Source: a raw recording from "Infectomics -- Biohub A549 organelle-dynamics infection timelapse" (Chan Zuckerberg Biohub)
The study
The archive films live human A549 lung adenocarcinoma cells carrying fluorescent organelle reporters, on a combined label-free and light-sheet microscope (Mantis), uninfected or infected with Zika or dengue virus. With this marker there are 12 uninfected, 6 Zika and 12 dengue fields.

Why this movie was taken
It is one field of many, from well C4, dengue virus at MOI 5, and was not chosen for what it shows. Top panel: fluorescence; green is G3BP1, a cytosolic protein that gathers in stress granules; magenta is an mCherry viral infection sensor. From general knowledge, not the record, such sensors are anchored in the endoplasmic reticulum and move into the nucleus once cut by the viral protease. Bottom panel: label-free phase of the same field, one plane. 44 frames, 27.6 min apart, from 4 h to 23.8 h after infection (taking the archive's 'hours post perturbation' as the first frame); 0.183 µm per pixel. No clock or scale bar is visible. Fluorescence is a projection that may miss part of the cells' depth, shown with gamma 0.7 and fixed contrast; the brightest parts can saturate. Bleaching, drift and focus are uncorrected. Fields of one well may overlap.

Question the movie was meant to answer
Do the distributions of G3BP1 and the sensor, and the cells' appearance in phase, change during dengue infection, and if so when and in which cells?

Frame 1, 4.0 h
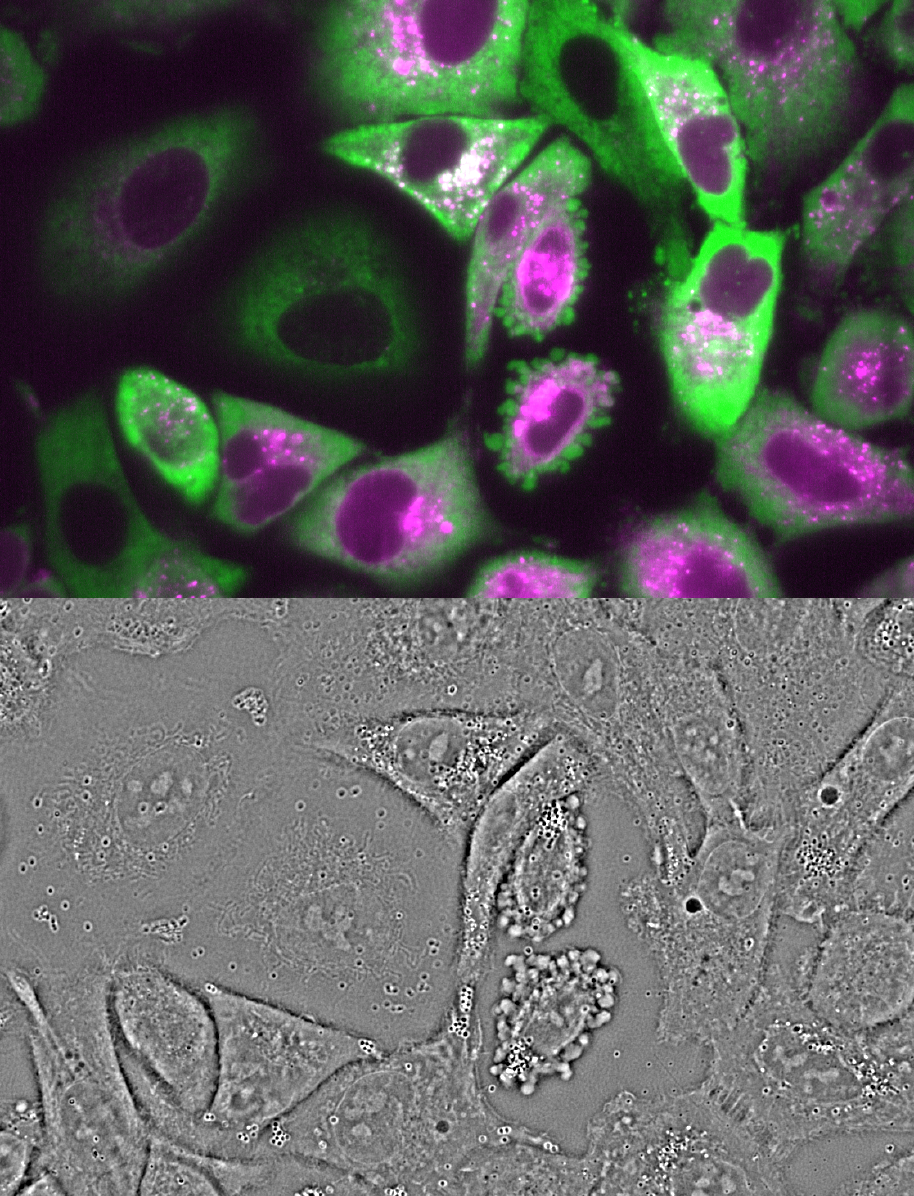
These A549 lung epithelial cells carry two reporters of infection. G3BP1 is an RNA-binding protein that normally stays dissolved in the cytosol. When translation stalls, it condenses with untranslated mRNA into stress granules. Dengue translates its polyprotein at the ER, and the viral protease there should cut the sensor, releasing mCherry to the nucleus. Flaviviruses are known to restrain stress granules, so infection need not produce them.

At 4 h the cells show no scattered stress granules: G3BP1 fills the cytoplasm smoothly, apart from one brighter juxtanuclear patch in the brightest cell, and is largely excluded from nuclei, though its level varies greatly between cells. Sensor signal sits mostly in juxtanuclear clumps and puncta, perhaps partly mCherry accumulating in lysosomes, since it resists acid and proteolysis. Many nuclei already hold a dim sensor signal, about 0.7 of the level around them, as in uninfected cells. This is therefore probably background, and infection must be judged by a rise within each cell.

Most cells are spread, with intact nuclei and nucleoli in phase, and the thinnest reveal thread-like organelles, probably mitochondria. Two neighbouring cells are blebbing, the lower all around and the upper along its free side, where it does not touch a spread neighbour; G3BP1-bearing cytosol fills the blebs while the bright sensor clumps stay central. They could be stressed or dying, or sisters respreading after division; their fate will help decide.

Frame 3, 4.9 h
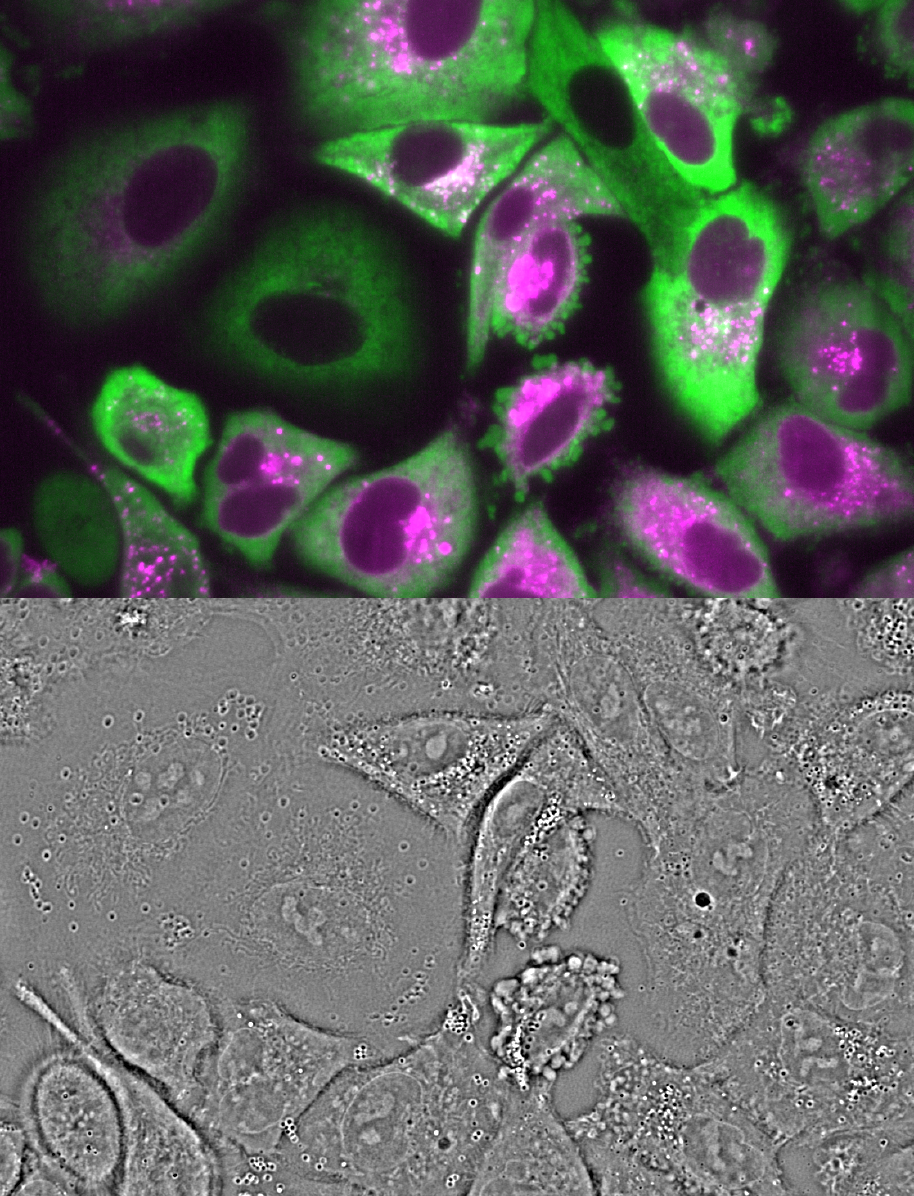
The cells still mount no visible stress response: G3BP1 stays diffuse, with no convincing stress granules, and no nucleus shows a clear rise in sensor signal. Sensor puncta only regroup near nuclei, consistent with ordinary vesicle traffic.

The two blebbing cells persist. Their blebs change shape and position from frame to frame, suggesting an active actomyosin cortex that repeatedly detaches and heals. Their nuclei still exclude G3BP1, arguing against lysis, but failure to respread over 55 minutes makes recent division less likely, though not excluded.

Near the upper right edge, a previously spread cell pulls in, then appears compact and blebbed, with weak reporter signal perhaps because it lies partly outside the imaged depth. At the lower left edge, another cell rounds into a smooth oval and G3BP1 now fills its former nuclear region. That is probably mitotic entry with nuclear envelope breakdown; chromosome separation would confirm it.

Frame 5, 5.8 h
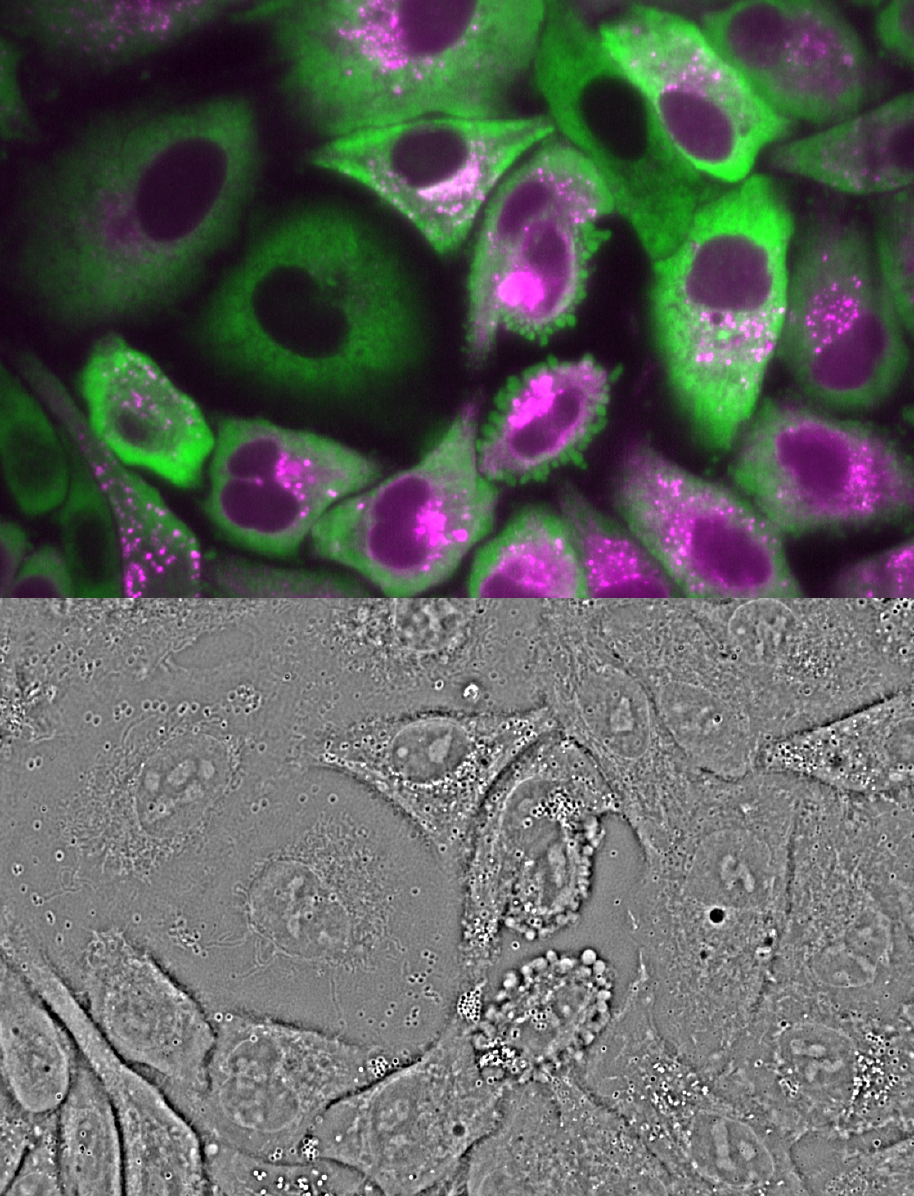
The cells are still dividing and remodelling normally, with no clear viral response: G3BP1 remains diffuse and no nucleus gains sensor signal convincingly. In the brightest cell, the juxtanuclear G3BP1 patch present since the first frame has tightened into one compact focus among the sensor puncta. A single long-lived focus beside the nucleus could be protein gathered near the centrosome, so it is not enough to call a stress-granule response.

The rounded cell at the lower left was indeed in mitosis. Two small round daughters occupy its place by 5.4 h, and by 5.8 h they have elongated and flattened, with G3BP1 spread through both. Such fast respreading makes it still less likely that the central blebbing pair are ordinary sisters after division.

The compact blebbed cell at the upper right has also flattened, and its nucleus and sensor puncta are visible again, so blebbing here can reverse and need not mean death. The central pair still bleb, probably through sustained cortical contractility. Their nuclei remain intact, while the upper cell's sensor deposits gather into a rounder juxtanuclear mass, perhaps clustered lysosomes.

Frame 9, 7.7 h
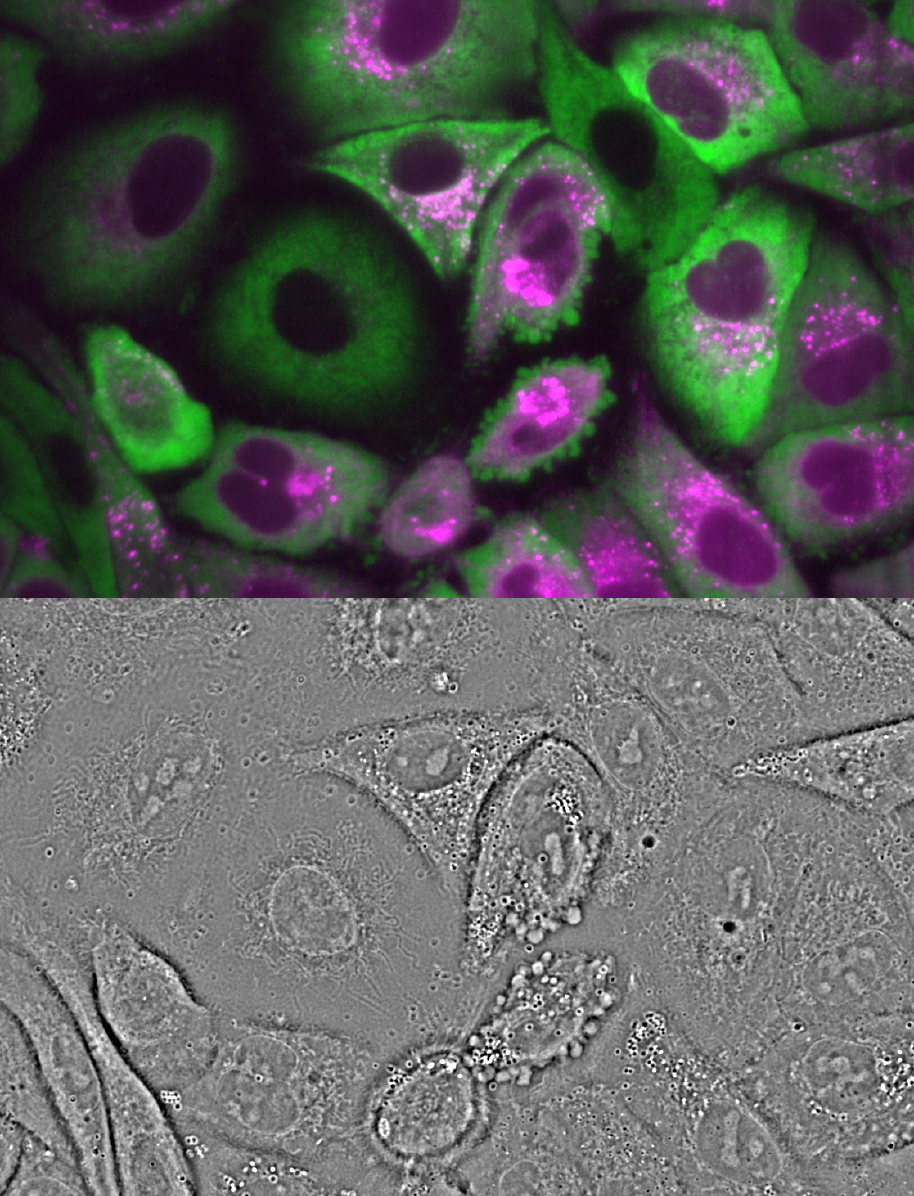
The cells are still cycling rather than showing a clear viral response: one neighbour of the lower blebbing cell rounds up between 7.2 and 7.7 h. It pulls in its spread edges and becomes a refractile ball, its dark nuclear area disappears as reporter signal fills the centre, and its sensor deposits collect to one side. This resembles the earlier mitotic entry, probably with nuclear envelope breakdown, but contraction from stress remains possible until daughters appear.

The brightest cell's G3BP1 focus stays compact from 6.3 to 7.2 h, then dims at 7.7 h without multiplying. A lone juxtanuclear body that lasts over three hours does not behave like a spreading stress-granule response. No nucleus convincingly gains sensor signal.

The central pair have now blebbed for 3.7 h without lysing or respreading, which argues for sustained contractility over rapid apoptosis. The upper one shows two nuclear profiles, with blebs mainly along one side; it may be binucleate, or a blebbing cell overlapping a spread neighbour.

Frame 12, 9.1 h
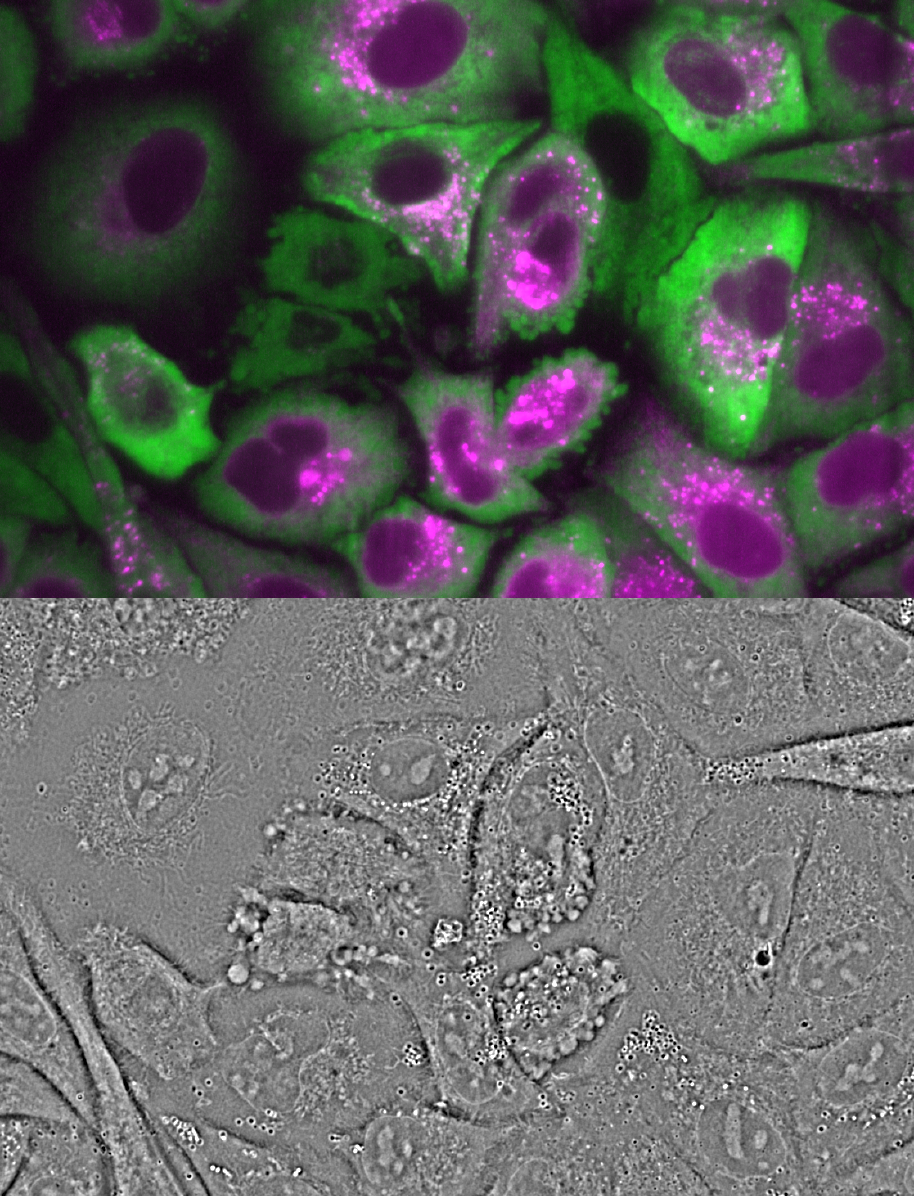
The cells keep dividing on a normal schedule, so infection, if established, has not yet blocked the cycle. The ball beside the lower blebbing cell was mitotic: by 8.1 h two daughters flank its site, with nuclei again excluding G3BP1. One extends a ruffled fan into open space at 8.6 h, probably actin-driven exploration, and withdraws it by 9.1 h.

The large, flat, almost sensor-free cell follows. It is spread at 8.1 h, but by 8.6 h it is a ball tethered by retraction fibres. G3BP1 fills it except for a central band, probably chromosomes aligned at metaphase. By 9.1 h two daughters are respreading with blebbed, ragged edges. With so little sensor, this lineage could be infected without reporting it.

The older pair still bleb, far longer than these daughters need to begin flattening. G3BP1 stays diffuse even through division, and no nucleus shows a convincing rise in sensor signal; dim signal in new nuclei could be mCherry trapped as envelopes reform.

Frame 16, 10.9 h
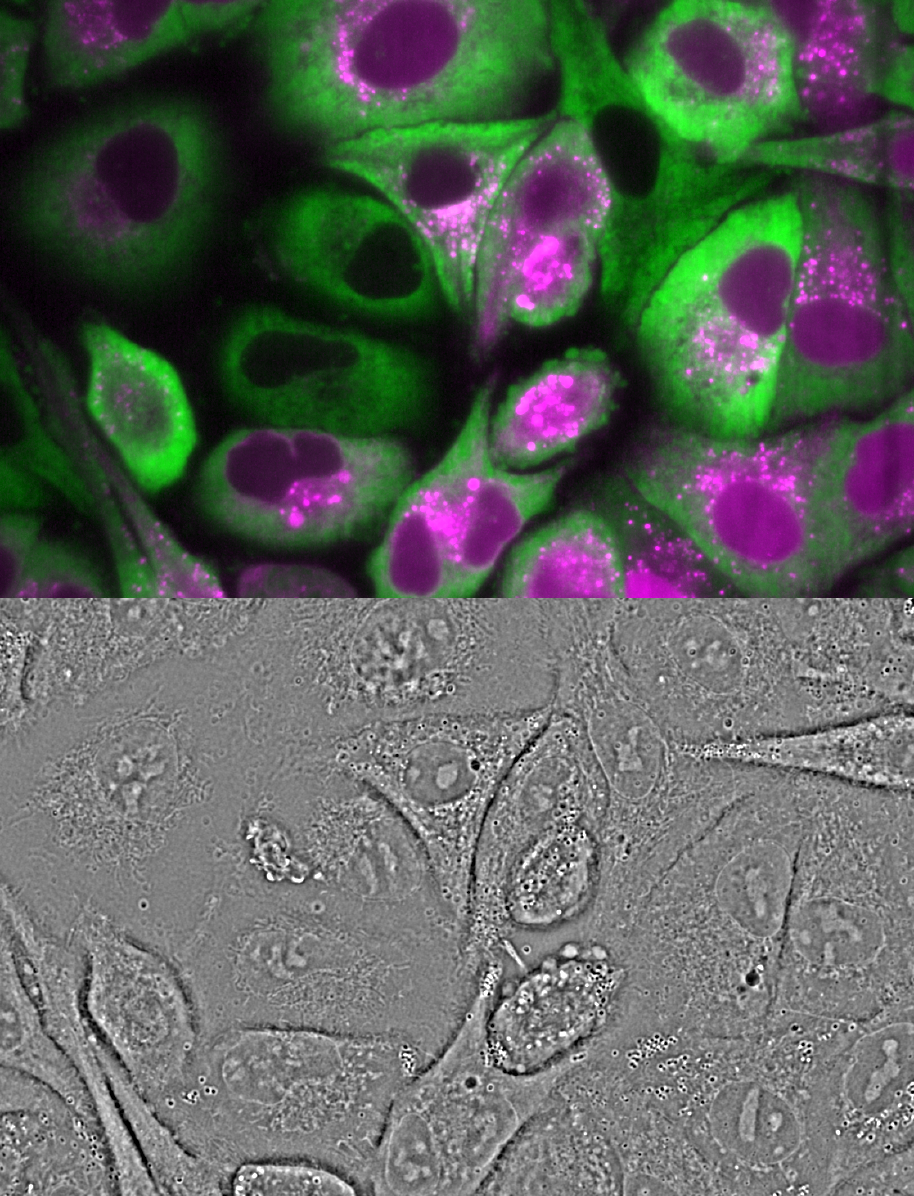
The newly divided cells re-enter interphase, but one pair undoes its division. The sisters born beside the lower blebber were separated by a clear boundary up to 9.1 h. At 9.5 h that boundary is gone, and from then on their two nuclei flank pooled sensor vesicles inside one G3BP1-filled outline. Cytokinesis has probably failed late, before the bridge between them was cut, leaving one binucleate cell. The sensor-poor daughters, by contrast, have smoothed their ragged edges by 9.5 h, exclude G3BP1 from their nuclei and keep spreading as two cells, so their blebbing was a brief part of mitotic exit.

The upper blebber changes late: its blebs persist through 10.4 h, then largely disappear by 10.9 h, leaving a smooth oval body sharply outlined in phase beside the other nucleus. This favours a compact cell overlapping a spread neighbour over one binucleate cell. Its cortex has reattached, at least for now. The lower cell still blebs around large sensor deposits.

G3BP1 remains diffuse, without convincing stress granules, but the sensor begins to enter some nuclei. In the lower right pair, nuclear signal rises from about 0.8 of the surrounding cytoplasm at 7.7 h to above it by 10.9 h, while two uninfected fields stay near 0.7. A similar sensor in another cell line enters nuclei from about 8 h of dengue infection [PMC9640912], so early protease cleavage is plausible.

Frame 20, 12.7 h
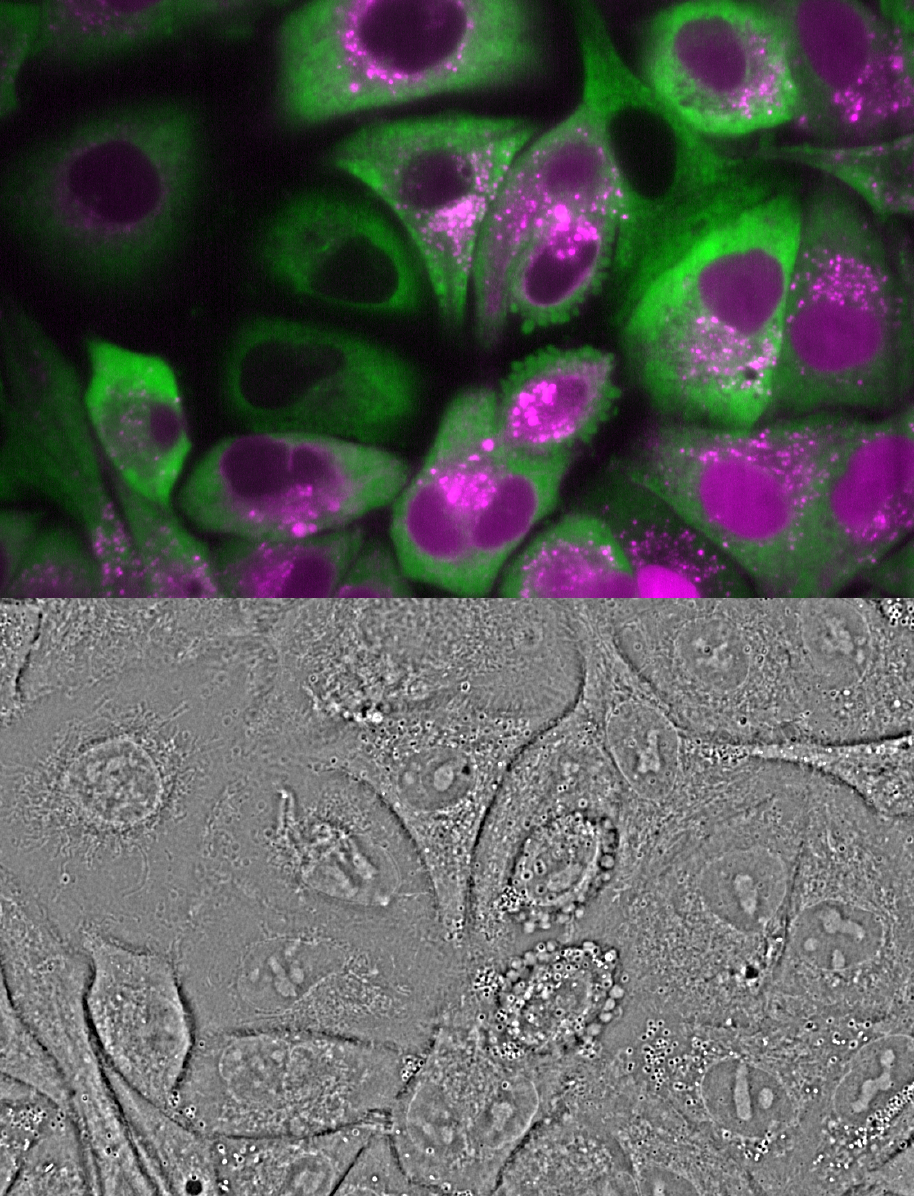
The sensor keeps moving into nuclei, cell by cell. In the lower right pair and the binucleate cell, nuclear signal now exceeds the surrounding cytoplasm about twofold, with G3BP1 still excluded, as expected if viral protease is freeing mCherry. The tall and brightest cells have hardly changed, so the infected cells, if that is what they are, are not in step. One nucleus at the lower edge carries intense, even sensor signal from about 10.4 h; it is cut by the field edge, so its rise cannot be followed.

The upper blebber stays smooth from 10.9 to 12.3 h, then by 12.7 h a fringe of G3BP1-filled blebs returns along its free edge. Its cortex probably cycles between bound and detached states as contractility varies. Its nucleus still excludes G3BP1 and holds little sensor, while the sensor deposits gather on one side. The lower cell never stops blebbing, yet neither lyses.

Below them, the two sister nuclei travel together within one G3BP1-filled outline around shared sensor vesicles for almost two more hours, so their merger into one binucleate cell lasts. G3BP1 remains diffuse, with no stress granules.

